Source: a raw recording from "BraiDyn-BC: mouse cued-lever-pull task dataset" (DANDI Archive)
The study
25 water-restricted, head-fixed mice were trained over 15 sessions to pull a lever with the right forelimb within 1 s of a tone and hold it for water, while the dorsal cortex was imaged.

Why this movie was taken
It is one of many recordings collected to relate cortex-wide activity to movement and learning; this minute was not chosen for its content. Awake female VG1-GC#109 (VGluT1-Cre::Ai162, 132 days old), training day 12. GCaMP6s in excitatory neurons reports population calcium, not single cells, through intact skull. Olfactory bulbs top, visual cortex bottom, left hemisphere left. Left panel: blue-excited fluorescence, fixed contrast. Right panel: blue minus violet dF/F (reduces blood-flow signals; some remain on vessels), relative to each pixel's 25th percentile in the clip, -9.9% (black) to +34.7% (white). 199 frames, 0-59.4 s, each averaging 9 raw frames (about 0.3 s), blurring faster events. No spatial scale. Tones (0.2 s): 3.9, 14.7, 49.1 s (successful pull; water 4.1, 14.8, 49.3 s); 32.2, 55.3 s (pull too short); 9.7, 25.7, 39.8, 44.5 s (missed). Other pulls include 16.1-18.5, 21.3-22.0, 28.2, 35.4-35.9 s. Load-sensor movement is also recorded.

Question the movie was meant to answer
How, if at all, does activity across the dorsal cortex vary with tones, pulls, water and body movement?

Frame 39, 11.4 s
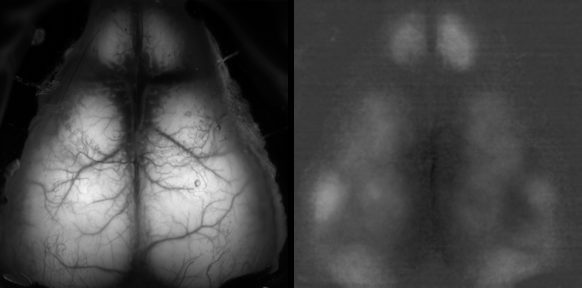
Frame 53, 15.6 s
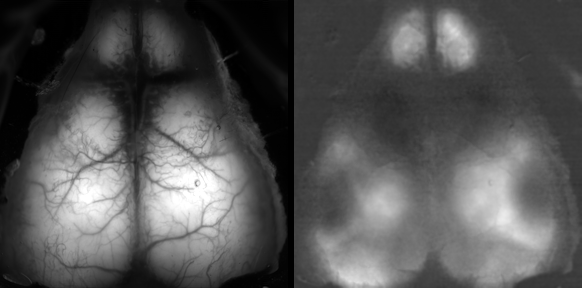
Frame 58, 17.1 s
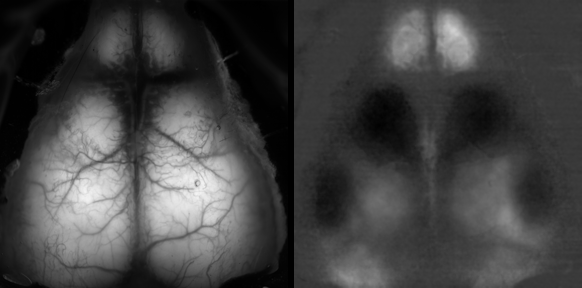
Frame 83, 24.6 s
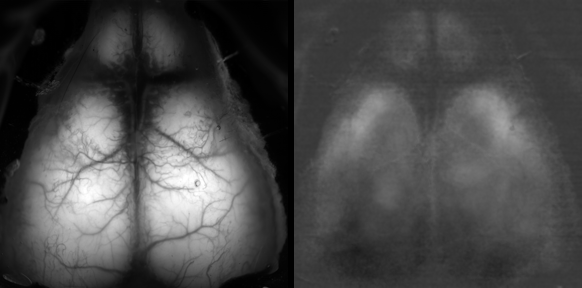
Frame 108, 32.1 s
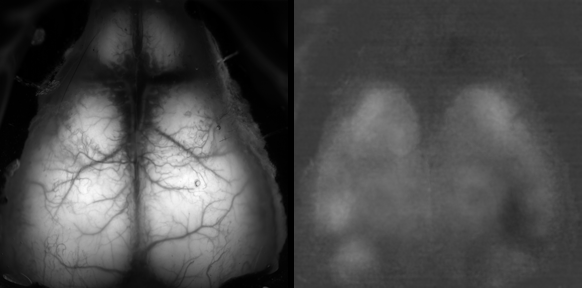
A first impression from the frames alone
Tones without a pull are still followed by island and bulb activity. Frames: islands, and to varying degree the bulbs, brighten after the missed tones at 9.7, 25.7, 39.8 and 44.5 s (clear at 27.0, 40.5 and 45.6 s). The notes report a mean rise after all nine tones that exceeds time-shifted tones. Inference: the cue probably triggers orienting, sniffing or a small limb or trunk adjustment even when no pull is made. This would be a learned or startle-like response separate from the instructed action. Similar island maps also occur around uncued pulls, so the tone is not the only trigger.

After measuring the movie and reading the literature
Ignored tones: bulbs brighten, cortex follows movement
In one mouse the olfactory bulbs brightened after all ten go-tones it ignored, while the limb-sensing cortex responded in proportion to how much the mouse moved; in a second mouse neither happened after two ignored tones.

The test this claim most needs, missed tones with video, breathing and full-rate load, cannot be run here. What can be run splits the observation in two.

Bulbs. After the four ignored tones the bulbs gain 6.8, 1.8, 3.0 and 6.2% dF/F, beginning 0.35-1.15 s later, also in uncorrected blue light. With day 4 of the same mouse this is 10 of 10 ignored tones; in another mouse it is 0 of 2, where both signals fell. The main-movie shift test for four tones is borderline (p=0.053).

Islands. Only 1 of 4 ignored tones clearly brightens the limb islands (25.7 s). At 39.8 and 44.5 s they change by under 1% and merely stand out as neighbouring cortex darkens; at 9.7 s lateral spots rise on brightening that had already begun. Relative to the cortex mean they rise after 4 of 4 (p=0.047), but equally at lever-quiet times without a tone (5.4 vs 5.5%). Two tones with pulls gave negative island values.

Movement. Across the 12 ignored tones in three movies and two mice, change in load-sensor movement ranks the relative island response (rho 0.97), and still does in this mouse's seven low-movement misses (0.94); permuting within movies gives p<0.001. The four main-movie misses alone cannot show it (rho 0.80, p=0.20). The link is present without tones and at rest. The most economical reading is that islands report uninstructed movement, which tones sometimes provoke. Against it, island values exceed the load prediction after 4 of 4 main-movie misses (p=0.067).

For bulbs, large responses go with movement (rho 0.76; within-movie p=0.028), but in the seven low-movement misses load does not rank them (-0.21), and nearly all exceed load-matched tone-free moments. A level-based regression disagrees: bulb residuals after tones are negative in 3 of 3 movies. So a tone-triggered arousal or sniff is possible in this one mouse, not shown.

Seen: timing, maps and correlation with load. Untested: body part, sniffing, learning, and cause. Averaging nine frames and 2-s load bins hide the order of events, and subtracting the cortex mean itself makes part of the relative island effect.

The nearest paper opened is PMC9905016: sounds evoke small movements that account for visual-cortex responses. PMC13326863 shows pure tones triggering body twitches. The dataset paper links bulbs to pupil dilation around pulls; I found no missed-tone analysis there. What is left as new is a bulb rise after ignored tones in one mouse.

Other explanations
1. Chance coincidence with spontaneous fluctuations (islands about 15-20%, bulbs about 10%). For: islands no greater than at pull-matched tone-free times; activity already rising at 9.7 s; main-miss bulb p=0.053. Against: nine tones p=0.005; bulbs 10 of 10 in this mouse.
2. Movement-independent tone response (islands about 10%, bulbs about 25%, where sniffing or arousal unseen by the load cell would count). For: low-movement misses raise the bulbs in 7 of 7; island residual p=0.067. Against: other mouse 0 of 2; negative bulb residuals in level regression; no breathing or pupil data.
3. Time-structured tone delivery: tones come 3-4 s after pulls end, so the baseline is selected to be quiet. For: removes the island effect in the matched control. Against: does not remove the bulb effect (9 overlapping times only).
4. Blood flow, motion, scaling or subtraction artefact (under 5%): a check.
5. Delayed lever pull: none within 2 s in 4 of 4 main misses; fits 3 of 6 in 681.

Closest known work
Nearest: PMC9905016 (opened): sounds evoke small stereotyped movements and arousal that account for sound-evoked V1 activity. Same logic; differs in passive listening, V1 and hippocampus, Neuropixels.
PMC13326863 (opened): pure tones, from about 50 dB, trigger whisker and whole-body twitches with pupil dilation. Differs: auditory cortex, no task; its neurons distinguish sound-evoked from spontaneous twitches.
PMC7332290 (opened): wide-field GCaMP in a cued task correlates with outcome-dependent movement. Differs: vibration cue, licking.
PMC12307678 (source, opened): OB matches pupil dilation around pulls; no missed-tone analysis found.
PMC13738511 / PMC13746218 (opened, abstract only): rotational phase at the cue predicts whether a mouse pulls a lever; dataset not stated in the abstract.
PMC9631115 (abstract only): learned stimulus-evoked mPFC activity without action.
Left as new: only the bulb rise after ignored tones, in one mouse; not found in the searches made.

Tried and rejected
Absolute island brightening as the claim: p=0.21. Load-independent island effect: p=0.067 main, 1.0 and 0.70 elsewhere. Bulb tone residual in level regression: p=0.77, 0.83, 1.0. Main misses alone cannot show the load link (n=4, p=0.20 and 0.60). Pull-matched controls in 681 and 1045: 0-1 valid start times, so no test (the p values printed in a check are meaningless); load-matched controls in 681: only 3. Motion and subtraction artefacts. Day 4 vs day 12 learning: one session each, unequal movement, undecided. P values are uncorrected; control times overlap.
Projection, averaging and excerpting: 9-frame averaging blurs onsets to about 0.3 s and load to 2 s, so order cannot be read; the clip's 25th-percentile baseline only shifts levels and cancels in before/after differences; subtracting the cortex mean can create relative island rises when other areas fall, and did so at 39.8 and 44.5 s; one chosen minute holds only four misses.

